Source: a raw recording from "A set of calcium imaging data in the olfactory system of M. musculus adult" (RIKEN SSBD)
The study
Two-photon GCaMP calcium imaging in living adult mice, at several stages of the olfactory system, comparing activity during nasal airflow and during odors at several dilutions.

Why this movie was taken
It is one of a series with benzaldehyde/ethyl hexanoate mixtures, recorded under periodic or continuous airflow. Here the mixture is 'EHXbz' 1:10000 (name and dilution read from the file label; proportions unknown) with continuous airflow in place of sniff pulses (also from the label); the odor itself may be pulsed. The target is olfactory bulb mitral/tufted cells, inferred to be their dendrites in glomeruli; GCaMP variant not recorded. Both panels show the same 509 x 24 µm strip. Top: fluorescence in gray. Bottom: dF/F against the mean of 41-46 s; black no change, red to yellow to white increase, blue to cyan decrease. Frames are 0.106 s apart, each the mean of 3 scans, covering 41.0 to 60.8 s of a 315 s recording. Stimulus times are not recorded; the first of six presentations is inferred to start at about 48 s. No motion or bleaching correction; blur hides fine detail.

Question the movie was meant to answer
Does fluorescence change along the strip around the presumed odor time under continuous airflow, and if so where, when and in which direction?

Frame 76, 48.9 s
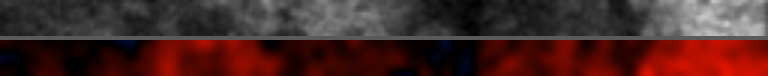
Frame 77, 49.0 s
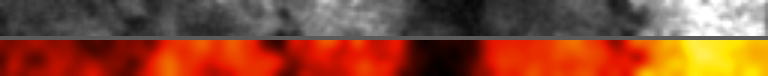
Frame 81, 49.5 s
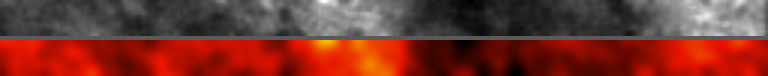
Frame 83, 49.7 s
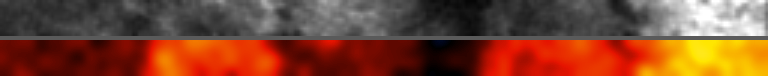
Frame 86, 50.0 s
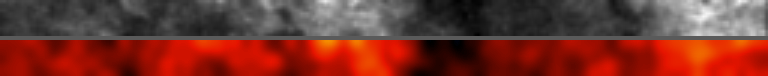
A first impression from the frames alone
Two population volleys 0.63 s apart, and only two, although the file label says airflow was continuous. The frames show broad calcium rises peaking at about 49.15 s and 49.8 s, with partial decay between them and no third peak near 50.4 s. No shared beat is visible before or after. Companion recordings under periodic airflow were noted earlier to give two volleys at the same spacing. Steady flow should remove sniff-timed input, so either odor delivery kept a pulsed clock, the animal's own breathing gates odor but not air input, or the bulb produces a burst pair of its own. The last two would be new information; the first is the plainest explanation.

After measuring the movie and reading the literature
Two odor volleys kept the sniff clock's spacing
In one recording of a mouse smell center labelled as steady airflow, an odor evoked two bursts about 0.6 seconds apart, the spacing also seen in two recordings with pulsed airflow, probably because the odor itself came in two pulses, although no delivery record exists to test that.

The tests that would settle the cause could not be run: no valve, flow or breathing trace comes with the record, five of the six inferred presentations were not provided, and the likely source paper is not openly readable. What follows separates what is seen from what is inferred.

Seen: mitral and tufted cell dendrites normally respond once per sniff. Here, with flow labelled continuous, 5 of 5 responding zones gave two calcium volleys in the one presentation available. The bright end peaked at 49.17 and 49.78 s, with a deep trough between and no third peak. Peaks were 19-39 times baseline noise, and displacement was small.

Also seen: a template that finds the 1.667 Hz sniff beat in 2 of 2 periodic movies (0.59-0.62 before odor) finds nothing above noise here (0.073, off-band peak 0.069). Any residual is at most about 12%, though one zone has a faint 1.72 Hz component.

The bright-end interval matches both periodic movies: 0.61 s here, 0.60 and 0.61 s there. That is the strongest evidence for a shared clock, and it rests on one interval per movie. Two other arguments are weaker than they first looked. Aligned traces correlate at 0.95-0.99, but a smeared copy still gives 0.83-0.94. Drive appears to fall to zero between volleys in 4 of 5 zones under an assumed 0.25 s decay, not in the fifth. Half-rise intervals differ between zones, 0.65 against 0.75 s. The mid-strip followed the bright end by 0.08 and 0.14 s in the two main volleys.

Could processing have made the pair? Averaging three scans gives 9.4 frames per second, about six per interval, and spatial blur cannot create a temporal trough. The main movie has no clipped dF/F or repeated frames. Excerpting does matter: 'only two' holds for 41.0-60.8 s, not the whole recording.

Inferred: odor was pulsed twice on the rig's clock, or flow was pulsed only during odor. I put this at 82%. Breathing (9%) or a bulb-made pair (6%) would need to match the rig's spacing by chance. The nearest paper opened, PMC3398873, found only a tonic odor response under continuous flow in anesthetized rats, and PMC3027679 found no slow rhythm under continuous clean flow. Both are rat studies with other signals.

If delivery was pulsed, what remains is ordinary: in this one example, pulsed odor drives paired volleys without a sniff beat in clean air. The first reader named that as the plainest explanation.

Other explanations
1. The animal's own breathing gates odor but not air input: about 9%. For: an anesthetized mouse could breathe near 1.6 Hz (general knowledge); whether this one was tracheotomized is not recorded. Against: it would have to match the rig's spacing by chance, from one interval; clean air shows no beat above noise. Image displacement showed no consistent rhythm, but that test never found a known breathing rhythm, so it does not count.
2. Burst pair made by the bulb: about 6%. For: nothing seen excludes it; inhibition could cut the first volley. Against: spacing equal to the rig's, and tonic-only response under steady flow in rats, a different species and indicator.
3. Label wrong, flow periodic throughout: about 1%. The beat found in both periodic movies is not found here.
4. Artefact: about 1%. No repeated frames and no dF/F clipping in this movie, little displacement, different timing in different zones. Remainder: causes not listed.

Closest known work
Nearest opened: PMC3398873, anesthetized rats, imposed nasal airflow at 1-10 Hz and continuous. Same: glomerular odor responses under periodic and continuous flow. Differs: voltage-sensitive dye, rat, sustained odor; continuous flow gave a tonic component only. Left as new: one example of two volleys at sniff spacing under flow labelled continuous, which is probably a delivery feature.
PMC3027679 (opened): double-tracheotomized rats; continuous clean airflow induced no slow rhythm. Matches the missing beat; differs in electrical recording and no odor in that test.
PMC7378796 (opened): sniff-locking in mouse calcium signals; no continuous-flow case in the passages read.
PMC12506969 (opened): airflow sensing in mouse bulb; no odor pulses under steady flow in the passages read.
PMC13330860 (opened): human bulb theta within a slow sniff; a lead for an intrinsic rhythm, not a burst pair at sniff spacing.
PMC5179112 (opened): respiration gates responses to optogenetic input in mouse; bears on the breathing rival.

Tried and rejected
Trace correlation as proof of matching clocks: weakened by the smeared-copy control.
Drive stopping between volleys in all zones: narrowed, since px 150-275 does not return to zero at 0.15 or 0.25 s decay constants.
Same zone lag in every volley: mid-strip lags the bright end by 0.08-0.14 s in 6 of 6 volleys by windowed correlation, but the periodic movie 12 second volley fits poorly (0.83), its half-rise lag is about 0.2 s and no peak was resolved there. Main movie alone: 0.08 and 0.14 s, fits 0.98-0.99.
Residual beat: px 150-275 had 0.010 at 1.72 Hz, above its other frequencies (at most 0.0039), which speaks against a completely absent beat. The template score (0.073) barely exceeds a neighbouring peak (0.069) and its frequency wanders between segments, so it is not claimed.
Breathing from displacement: inconsistent, no positive control. Injection control confounded by phase. Checks returned nothing and a check had a syntax error; rerun.
Peak heights in periodic movie 10 are underestimated: up to 12.7% of dF/F pixels clip, and up to about 6% of gray-panel pixels saturate in all three movies.

